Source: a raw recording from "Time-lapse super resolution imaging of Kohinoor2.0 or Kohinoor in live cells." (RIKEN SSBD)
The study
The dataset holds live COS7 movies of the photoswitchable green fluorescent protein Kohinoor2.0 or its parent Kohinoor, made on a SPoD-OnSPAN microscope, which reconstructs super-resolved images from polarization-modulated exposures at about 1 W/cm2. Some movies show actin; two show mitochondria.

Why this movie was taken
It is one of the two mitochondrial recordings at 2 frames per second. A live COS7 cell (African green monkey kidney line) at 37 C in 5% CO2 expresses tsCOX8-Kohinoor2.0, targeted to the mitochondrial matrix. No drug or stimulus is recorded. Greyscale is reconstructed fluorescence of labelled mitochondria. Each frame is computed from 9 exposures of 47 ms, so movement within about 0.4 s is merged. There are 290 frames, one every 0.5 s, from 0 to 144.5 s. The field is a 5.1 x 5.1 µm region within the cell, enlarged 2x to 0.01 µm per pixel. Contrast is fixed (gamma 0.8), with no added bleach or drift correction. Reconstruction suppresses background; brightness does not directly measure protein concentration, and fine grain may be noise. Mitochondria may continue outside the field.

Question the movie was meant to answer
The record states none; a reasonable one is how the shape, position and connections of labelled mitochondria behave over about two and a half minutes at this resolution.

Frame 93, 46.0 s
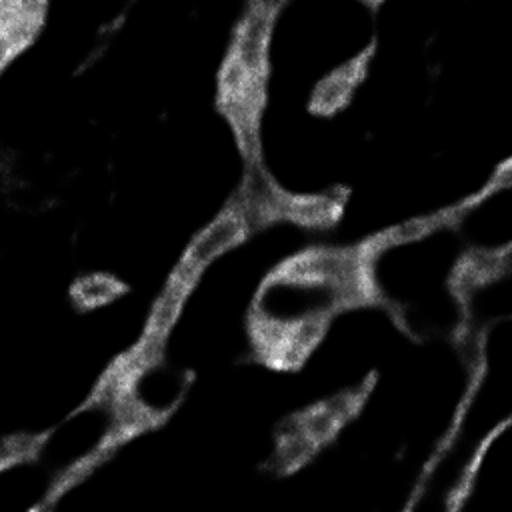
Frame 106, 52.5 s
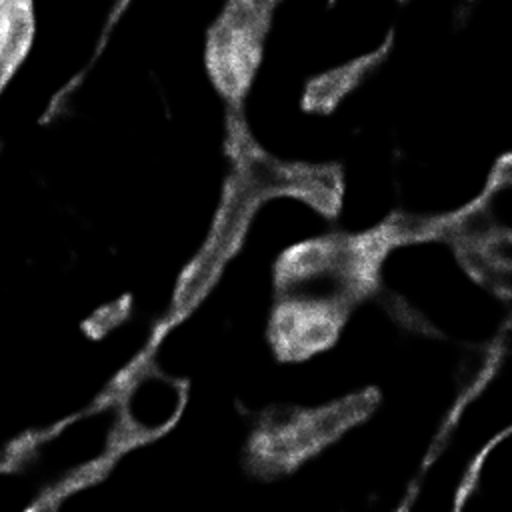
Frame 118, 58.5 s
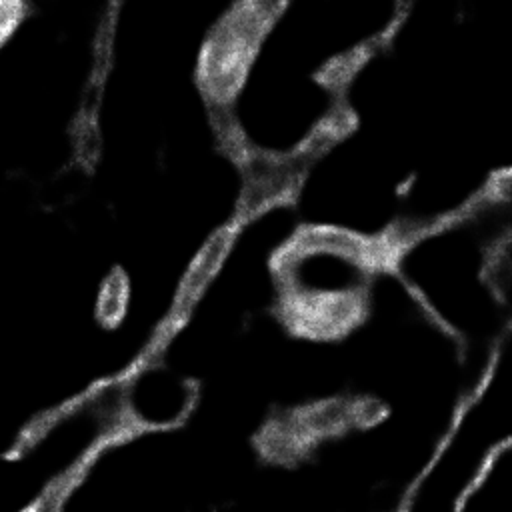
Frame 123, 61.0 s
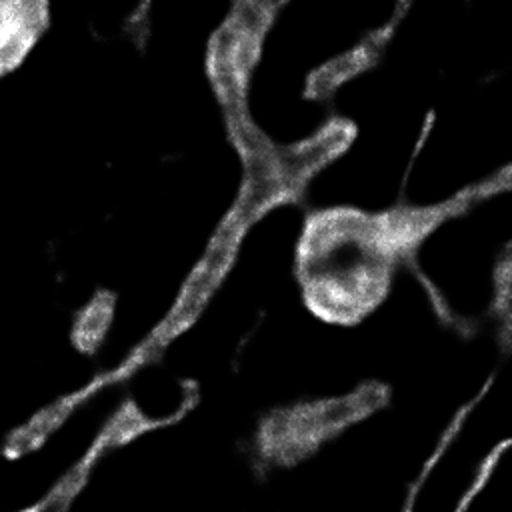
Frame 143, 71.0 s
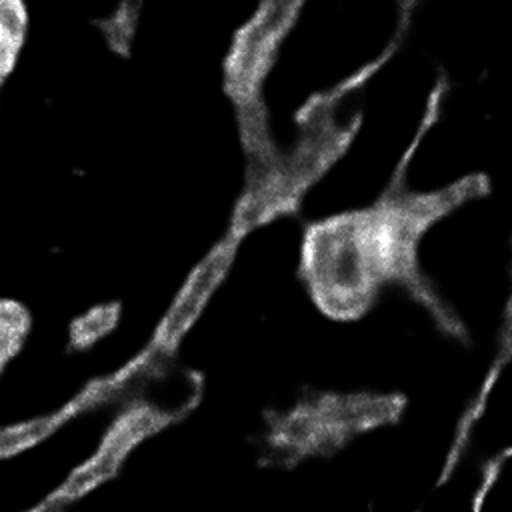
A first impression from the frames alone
The ring mitochondrion's hole repeatedly gains a grey floor while the hook's hole stays black: a cup that tilts versus a flat loop. Seen: the large hole is black near 46 to 49.5 s and 58.5 s, shrinks with grey matrix signal inside it from 61 to about 86 s (almost filled at 74 s), then clears to black by 96 to 106 s, without the outer contour breaking. The hook's hole, in the same frames, stays near background. Known: ring-like mitochondria in projection can be indented spheroids. Inference: the ring mitochondrion may be a cup or folded sheet whose mouth turns relative to the focal plane, whereas the hook is a thin tubule loop. These would be two different origins of a ring in one field, and reversible tilting or folding within seconds is little described.

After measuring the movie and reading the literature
Mitochondrial ring's hole greys when it narrows
In one ring-shaped mitochondrion the dark central hole narrowed and turned grey for about 30 seconds, then reopened black; more light filled it than blur at other holes would give, but one image plane cannot show whether that is a thick overhanging wall or the floor of a cup.

What is seen, in one mitochondrion of one cell: the hole of a ring-shaped mitochondrion is black at about 43-52 s and near 58 s, holds grey signal from 61 to about 92 s, and is then black to the end. At its greyest the floor is about a quarter of the rim's brightness. The hook's hole stays near zero in 234 of 234 frames. Repeated frames, saturation and loss of overall sharpness are excluded. The one other movie has no comparable ring.

The test that would settle the cause, imaging in depth, cannot be run. The image is one plane, computed from nine exposures over 0.42 s by a reconstruction that clips faint signal. That processing could have exaggerated the difference between black and grey, and could hide a thin floor at other times; projection could put out-of-plane wall into the hole.

The comparison with the hook was not like with like. In the grey period the ring's hole has a radius of about 0.16 um, the hook's about 0.29 um, and floor brightness follows hole size (rho -0.89). Diffraction blur of a simple through-hole predicts the timing of the change. So narrowing is the main correlate, and black against grey alone does not show two kinds of ring.

But blur does not explain the amount. At the same inscribed radius, 13-16 px, the ring's floor is 0.081 and the hook's 0.004. Blur wide enough for the ring overpredicts the hook in 26 of 26 of its narrow frames, and the Fig4c gaps as well. The ring needs a blur of 8.1-8.4 px at 68.5-82.5 s; the hook and gaps need 5-7.6 px. In 20 of 29 frames of that period the floor exceeds even diffraction blur. Extra signal in the hole is therefore likely, with the caution that the ring's rim is brighter and thicker than the controls and that outlines come from blurred images.

Its source is untested. I favour a thick or folded body whose walls slope or overhang: the inner edge is softer than the outer, strands cross the outline at 73-77 s, and early frames look like a doubled-back tubule. A tilting cup remains possible. Its predicted signature, constant outer area with signal traded against hole area, was not found.

The source paper shows such movies for fusion and fission and does not mention rings in the passages read. The nearest paper I opened, PMC5762872, shows that ring-looking mitochondria in uncoupled cells are mostly indented spheroids. What is left as new is a half-second time course of one hole greying and clearing without recorded treatment: a modest case of a known ambiguity.

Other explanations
(1) In-plane blur from the narrowing rim alone: about 15%; counts above go against it, but the outline used is itself blurred, and the ring's brighter, thicker rim (about 130 v 83) may blur more than the controls. (2) Tilting cup or thin floor (the reader's): about 15%. For: extra floor in 20 of 29 frames and at matched radius. Against: outer area not constant; body share of field signal rises from 0.21 to 0.26-0.28 before the greyest period and falls to about 0.23-0.25 during it, not a neat trade with hole area; floor exactly 0 for most of the movie, though background clipping could hide a thin one. (3) Local z movement of this object: not testable, can accompany any of these. Global focus is disfavoured: sharpness and outer edges hold while the hook stays black. (4) Motion smear within 0.42 s: about 5%; floor correlates negatively with hole speed (rho -0.24) and frame difference (rho -0.32), but one-frame peaks such as 75.5 s could still be smear. Favouring the overhanging wall over (1): inner edge 12-17 px wide while the same body's outer edge is about 5 px, strands inside the outline at frames 146-155, tubule-like doubling back in frame 1.

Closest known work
Nearest: PMC5762872 (opened in passages): CCCP-treated MEF and HeLa mitochondria that look like rings by light are mostly indented spheroids without a through-hole by FIB-SEM; the weak centre is a lumen or thin matrix. Same: ring image with a weak centre, and the ambiguity. Differs: uncoupler-treated, confocal every 4 s, fixed-endpoint 3D, no reversible floor in the passages read. PMC12377718 (opened in passages): lasso, donut and blob mitochondria in gastric cells, lassos breaking and reforming live, some in normoxia, with 3D models; no hole-floor measurement in the passages read. PMC12211560 (opened in passages): sphere-tubule transitions, background only. PMC4247758 (not opened): mitochondrial spheroids. PMC8350982 (opened): source. Left as new: only a 0.5 s time course of one hole greying and clearing.

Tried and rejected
My first version blamed blur for about 75%; the control run for this version went against that and it was narrowed. Equal-depth area by connected components leaked and was replaced by ray-based radius. Outer-edge widths returned 0 in some frames and were not used there. Population floor-size curve: most small spots are tubule cores, so it is not evidence about through-holes; points labelled hook there are cores too. In a check the 'other holes' of the main movie at frames 69-82 near x 270-285, y 304-330 are the ring before its track starts, and two of the 15 Fig4c entries are cores; neither is counted as control, except that the 13 of 15 includes the two cores. Early openness of the ring: spill level 16-25 against rims of about 80-120 in frames 1-13, suggested, not shown. Searches for reversible cup-ring tilting found nothing closer.

